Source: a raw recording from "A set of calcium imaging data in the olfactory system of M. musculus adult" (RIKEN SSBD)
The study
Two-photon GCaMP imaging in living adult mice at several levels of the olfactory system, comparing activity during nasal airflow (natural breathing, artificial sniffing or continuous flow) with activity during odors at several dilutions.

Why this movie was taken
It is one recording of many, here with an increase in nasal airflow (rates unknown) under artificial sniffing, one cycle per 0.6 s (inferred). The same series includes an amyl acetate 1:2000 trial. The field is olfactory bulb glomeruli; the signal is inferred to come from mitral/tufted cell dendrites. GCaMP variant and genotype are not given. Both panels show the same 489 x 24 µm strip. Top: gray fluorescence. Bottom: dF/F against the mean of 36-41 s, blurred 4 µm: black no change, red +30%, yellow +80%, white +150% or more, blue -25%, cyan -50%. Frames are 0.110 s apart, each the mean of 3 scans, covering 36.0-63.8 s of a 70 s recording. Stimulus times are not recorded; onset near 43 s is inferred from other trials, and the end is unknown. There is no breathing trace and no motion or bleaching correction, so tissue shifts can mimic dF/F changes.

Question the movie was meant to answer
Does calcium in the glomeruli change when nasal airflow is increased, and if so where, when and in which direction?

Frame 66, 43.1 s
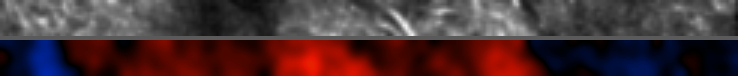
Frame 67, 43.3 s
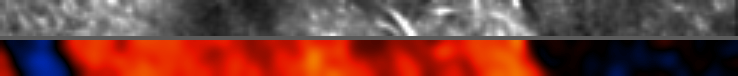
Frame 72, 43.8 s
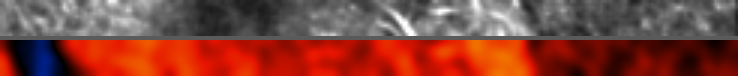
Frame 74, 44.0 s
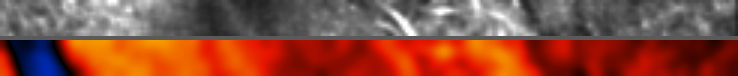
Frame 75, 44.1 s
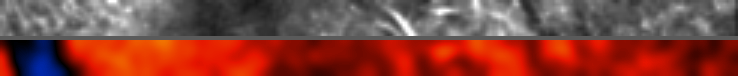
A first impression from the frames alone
One narrow dendritic structure is held low and quiet while tissue on both sides is strongly driven. Seen: the strip, some 20-25 µm wide, stays below its mean from about 42.7 s and barely fluctuates through the strongest seconds, while neuropil on both sides swings with each sniff. It is lowest near 46.2 s, when the neighbouring response has already halved, and it is still mostly low at 50.7, 51.1, 51.8 and 54.2 s. Established: periglomerular and short-axon cells can inhibit mitral/tufted dendrites. Inference: steady inhibition or loss of input to one cell's dendrites could hide beneath neuropil light, and would look deepest once that light wanes. The fall began just before the rise, and a slow focus change is a real alternative. If real, this is the only candidate for decreased activity during increased flow, and it is at the level of a cell and not of a glomerulus.

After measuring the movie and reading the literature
A smell-center patch goes quiet when airflow rises
In one recording of one airflow increase, a small patch of nerve-cell branches in a mouse's olfactory bulb stopped its irregular bursts for several seconds while almost all the tissue around it brightened; whether the airflow caused this is untested.

First, what could not be tested: there is one flow trial, no logged onset, no static marker and no pharmacology, so cause and mechanism are open.

What is seen is clear. When airflow rises, almost the whole strip brightens; one branched structure at the bright left end does not. It is 14-15% below baseline from 43.2 to 48 s while the flank is up 58% and then 28%. Mean and fluctuation fall in 24 of 24 tiles of the structure. Along the strip, 2 of 31 bins fall and 29 rise.

The first reader's description needs changing. At rest the structure is not placid: it bursts irregularly every two to four seconds, and five sampled sub-regions burst together. It is therefore more likely a tuft of coupled dendrites than one cell, though the strip is too narrow to show a glomerulus. Large bursts stop for 7.8 s around onset; the 15 other intervals are at most 3.8 s. Bursts of +20% injected into this period are detected 26 of 30 times, smaller ones often are not, and one small event may remain at 43.7 s. The early fall is the tail of a burst.

Several measurements weaken the reading. The baseline contains a large burst, which exaggerates the dip: only 9% of dip frames are below the pre-flow minimum. A lower-right branch and the left edge do not dip clearly. A Poisson model gives a gap this long a chance of 0.03-0.08, and 0.44-0.87 somewhere in the two movies; a more regular model makes it very unlikely. The odor movie has an equally quiet window late on. In that trial the structure keeps bursting during the response, but it too steps down by 9%, in 21 of 21 tiles. I therefore do not claim airflow specificity.

Focus change fits poorly: lateral shift averages under 0.1 px and the pattern is better preserved than in the flank, though an axial part of the steady dip remains possible. Neuropil light would hide the dip. Averaging and blur cannot produce it.

The record has no text and the probable source could not be opened. The nearest paper I opened shows suppression by clean-air inhalation in 21 of 231 superficial tufted and 2 of 89 mitral cells (PMC6597857); M/T glomeruli are also suppressed by odor (PMC11908152). What I did not find is a seconds-long loss of bursting in a tuft at a flow step. I rate it a real event, with about even odds that airflow suppressed it. Repeated flow steps with a red marker, scored by burst rate, would decide.

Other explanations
1. Chance quiet spell after a cluster of bursts, with a slow upward trend (about 30%). For: n=1; Poisson estimates above; a similarly quiet window and a weaker step-down in the odor movie. Against: gap twice any other; starts close to flow onset; other intervals more regular than Poisson (CV 0.26-0.40).

2. Focus or tissue shift (about 8%). For: no static marker; structure sharpness falls 6% and the dip map follows resting brightness (r 0.84) as well as the burst map (r 0.83). Against: left-field shift in the dip averages under 0.1 px; pattern correlation 0.974 against 0.942 in the flank; lateral shift is larger in the odor trial with a smaller dip. Axial shift is not excluded for the steady part.

3. Lost sensory or centrifugal drive, or brain-state change, instead of inhibition (about 10%). Untested.

4. One cell's dendrites, as the first reader proposed (about 2%). Several branches over at least 30-40 µm burst together; one large tuft is not excluded.

5. Processing. Averaging 3 scans, the 4 µm blur and 3x enlargement cannot make a fall in grayscale or remove bursts selectively here. The 36-41 s baseline includes the 40.1 s burst and so exaggerates the blue. The contrast cap clips 0.26% of pixels, mostly understating bursts. The 24 µm strip hides whether this is a whole glomerulus.

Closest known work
PMC6597857 (passages read), the nearest. Same: two-photon GCaMP with artificial inhalation; phasic suppression linked to clean-air inhalation in 21 of 231 superficial tufted and 2 of 89 mitral cells. Differs: somata, suppression by each inhalation, no flow step. Left as possibly new: seconds-long loss of irregular bursts across a group of dendrites at a flow increase.

PMC11908152 (passages read): M/T glomeruli suppressed by odor as population excitation grows, awake mice. Same sign and scale; different stimulus.

PMC6474342, Economo 2016 (tried, not open; known only through citations): MTC glomeruli suppressed, suppressed fraction tracking excitation.

PMC3027679 (passages read): deodorised flow changes spontaneous M/T firing in rats and gives suppressive respiratory patterns in some units.

PMC3578271 (passages read): juxtaglomerular cells inhibited by odor; no spontaneous neuropil transients except with deep breaths.

PMC6367436 (passages read): strong lateral inhibition of M/T cells is scarce and comes from few glomeruli.

PMC13116878 (passages read): stable glomerulus-specific basal activity, permitting graded decreases.

PMC12506969 (passages read): airflow engages inhibitory bulb neurons.

PMC3610170 (passages read): M/T imaging; background only.

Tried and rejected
Motion: sub-pixel. Sharpness and pattern correlation: no defocus specific to the structure, though its sharpness fell 6%. Saturation and repeated frames: 0.26% and none. Neuropil contamination as cause: wrong sign. Dip map against burst map: not decisive, both follow resting brightness.

Withdrawn after checking: 'not sniff-coupled' as a general statement. The structure's amplitude near 1.64 Hz is 0.011 during flow (flank 0.154), but before flow it is 0.033 against 0.040 in the middle patch, and 0.058 after 57 s against 0.071 in the flank. Also withdrawn: 'they alone lose most of their fluctuation' (the second bin loses 42%), and the odor trial as a clean negative. Correlation between sub-regions falls to 0.03-0.63 in the dip, as expected if shared bursts are lost, but it does not prove that.

